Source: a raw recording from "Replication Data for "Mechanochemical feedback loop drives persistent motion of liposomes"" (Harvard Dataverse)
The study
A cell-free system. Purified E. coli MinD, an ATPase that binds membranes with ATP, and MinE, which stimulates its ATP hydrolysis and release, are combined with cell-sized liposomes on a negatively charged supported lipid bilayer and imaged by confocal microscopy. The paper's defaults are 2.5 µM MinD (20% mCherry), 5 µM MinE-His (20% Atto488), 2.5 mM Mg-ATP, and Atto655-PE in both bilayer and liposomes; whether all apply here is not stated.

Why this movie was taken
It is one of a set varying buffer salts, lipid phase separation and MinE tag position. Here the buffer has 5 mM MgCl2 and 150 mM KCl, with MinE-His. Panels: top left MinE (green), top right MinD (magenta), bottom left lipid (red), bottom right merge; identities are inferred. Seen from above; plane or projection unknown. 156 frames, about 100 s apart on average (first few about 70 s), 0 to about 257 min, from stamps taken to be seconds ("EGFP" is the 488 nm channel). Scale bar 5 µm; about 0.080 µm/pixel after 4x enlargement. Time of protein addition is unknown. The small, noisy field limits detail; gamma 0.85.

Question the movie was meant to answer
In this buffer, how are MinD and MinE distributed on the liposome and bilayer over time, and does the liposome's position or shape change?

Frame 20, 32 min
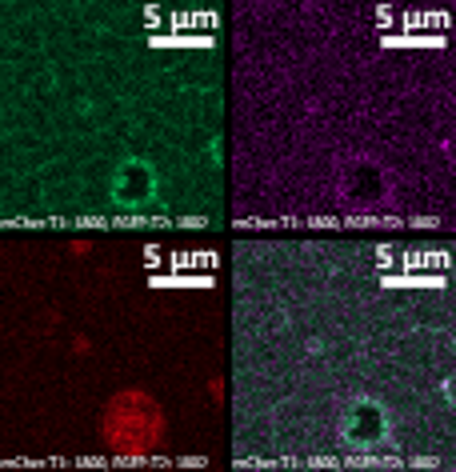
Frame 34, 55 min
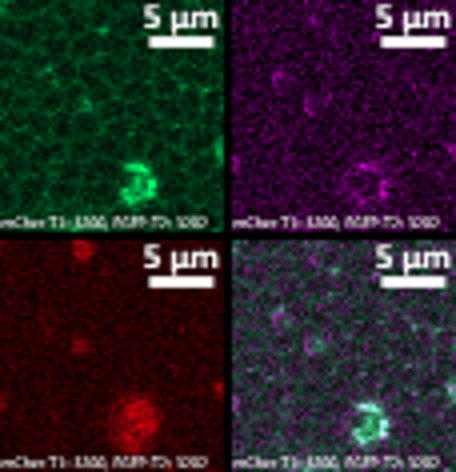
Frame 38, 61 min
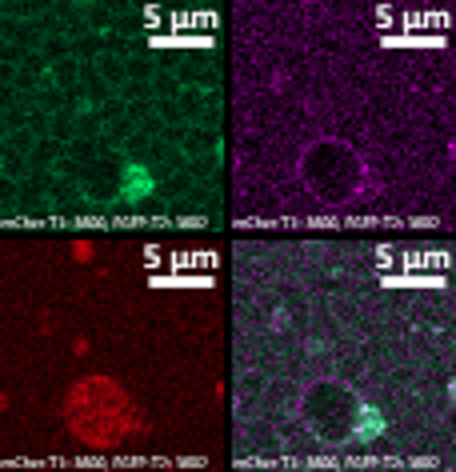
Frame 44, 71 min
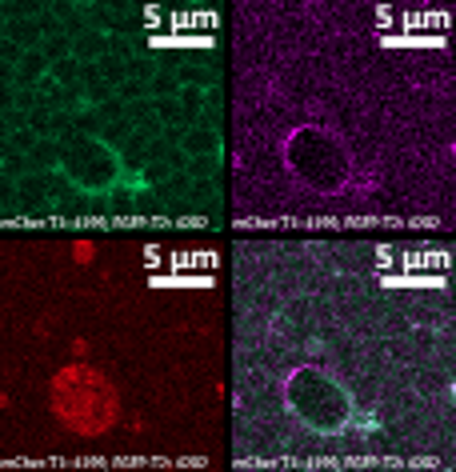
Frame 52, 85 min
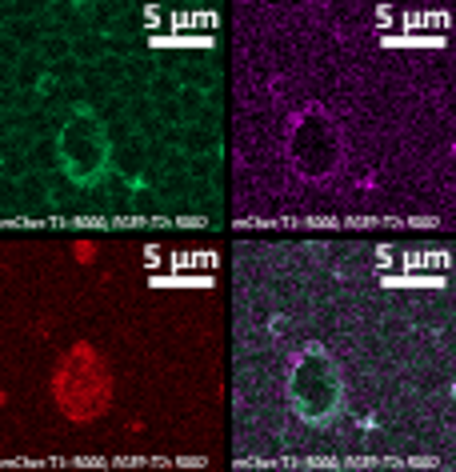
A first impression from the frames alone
Stick–slip adhesion: MinD and MinE invade the contact, then the liposome jumps to fresh bilayer and the cycle repeats. Seen: MinE rings the contact and moves inward with MinD. The dark core fills by about 55-61 min and the lipid body moves about 3 µm onto a new protein-free zone while neighbouring objects stay put. A ring closes again at 85-108 min and a second jump of about 2 µm follows at 108-111 min. The earlier summary reports the same double sequence, at other times, in a second liposome in this buffer. Inference: slow protein invasion loads an adhesion switch and slip onto bare bilayer resets it, so a biochemical cycle becomes stepwise motion without motors or filaments. Untested alternatives are local flow, random detachment and release of tension.

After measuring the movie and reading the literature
A liposome shrinks its foothold, then jumps sideways
In all four cycles seen, two in each of two liposomes that were probably in one sample, bacterial Min proteins crept inward under the liposome, its outline near the bilayer shrank by about a fifth to a third in width, and it then shifted 2-3 µm sideways within minutes and regained its full width; what causes this was not tested.

No control without ATP, MinE or protein is available, and both liposomes that jump probably come from one sample, so the cause is untested. What is seen is clear.

MinE, then MinD, spread inward from the rim of the dark patch beneath the liposome while the lipid disc near the bilayer shrank from 5.8 to 4.65 µm. Between frames 34 and 37 the liposome moved 2.75 µm and its disc recovered to 5.7 µm. The sequence repeated: the disc fell to 4.52 µm, then a 2.06 µm move at frames 66-69 and recovery. Neighbours, mesh and focus were steady. A second liposome in this buffer did the same twice. In 4 of 4 cycles the order was MinE entry, footprint loss, jump, and the footprint sawtooth holds at every threshold tried. The two backgrounds change in step (r = 0.87), so this is two liposomes, not two experiments. None of three movies without MgCl2 showed collapse and jump, but salt is confounded with size and preparation.

Several measurements go against the first reading. The bilayer ahead was not bare; it carried near-background Min protein and only its centre was dark after landing. The contact sat filled for about 13 minutes before jump 1, and the ring was not closed at jump 2. The liposome crawls between jumps. The second liposome later fills with MinE for two hours, without MinD enrichment, and stays put; it also makes two smaller steps outside the scheme. Both stop after two cycles.

The best account, an inference, is that Min proteins entering the contact make adhesion retract until the liposome tips off its small foothold and re-spreads beside it, where tight contact excludes the proteins again. Changes of membrane tension, or chance detachment, remain possible. A change of imaging height could mimic shrinkage, as the plane is unknown, but would not move the liposome sideways past still neighbours.

Min-driven liposome motion is the source's title result; its text was not readable and may describe these jumps. The nearest paper opened, PMC7986748, shows adhesion-assisted spreading of flat vesicles with the same proteins and salts. What may be new is the footprint-collapse and jump cycle, a variant of a known effect. Decisive tests: footprint against jump time in many independent samples, a salt series at matched size, and ATP-free or MinE-free controls.

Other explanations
1. Tension or volume change of the vesicle, with protein entry as accompaniment (about 15%). For: buds, tubules and shape change, mainly in liposome 2; near-plane lipid falls before jumps. Against: width returns each time; MinE entry leads footprint loss by 3-6 frames in 4 of 4. Order is not cause.
2. Random detachment or local flow (about 10%). For: no control, four events, directions differ (150° and 30° in the main movie). Against: neighbours still; moves fall at or just after diameter minima (p 0.013, 0.027).
3. Pulling by a neighbour or tubule (about 7%). For: liposome 2 nears other lipid bodies. Against: main jumps lead towards no large visible object.
4. Change of imaging height rather than contact (about 5%). For: plane or projection unknown. Against: neighbours and mesh steady, sideways move in all channels.
5. Drift, splice or threshold artefact (<3%): checks.
Not exclusive: the source's persistent glide made intermittent by stronger adhesion in 5 mM Mg, 150 mM KCl. For: trailing MinE crescent and crawl after jumps. Salt is confounded with liposome size and preparation.

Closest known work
Nearest opened: PMC7986748 (passages): MinDE on flat vesicles over a bilayer; adhesion plus Min oscillations give progressive spreading and tubules, and 150 mM KCl with 5 mM MgCl2 promotes membrane adhesion. Same proteins, salts and adhesion logic. Left as new: a whole liposome whose footprint shrinks, jumps and recovers.
Fu et al. Nature Physics 2023 (source, no PMC id, not opened): same system, persistent motion by title; jumps unknown.
PMC12378535 (passages): cites Min waves driving 'continuous' GUV motion by a mechanochemical loop; not jumps.
PMC12931262 (passages): stick-slip vesicle motion driven by an internal rotating magnetic particle; different cause.
PMC11607352 (opened): only cites the source.
PMC12080341 (abstract only): passive drift up ligand gradients, no cycle.

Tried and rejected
MinE filling as sole trigger: rejected by late filling without a jump in liposome 2 and the open ring at main jump 2. Landing on protein-free bilayer: rejected. Jump direction set by the gap in the MinE ring: inconclusive, each ring has two weak sectors. Late MinE rise in the main movie: normalisation to a falling background. Threshold dependence of the sawtooth: tested, it persists. MinE-dark area is measured inside the lipid disc, so it shrinks partly with the disc; the order test is therefore not fully independent. Fig-4 after about frame 30: liposome leaves and the tracker changes object. One neighbour track contaminated by the liposome was dropped.

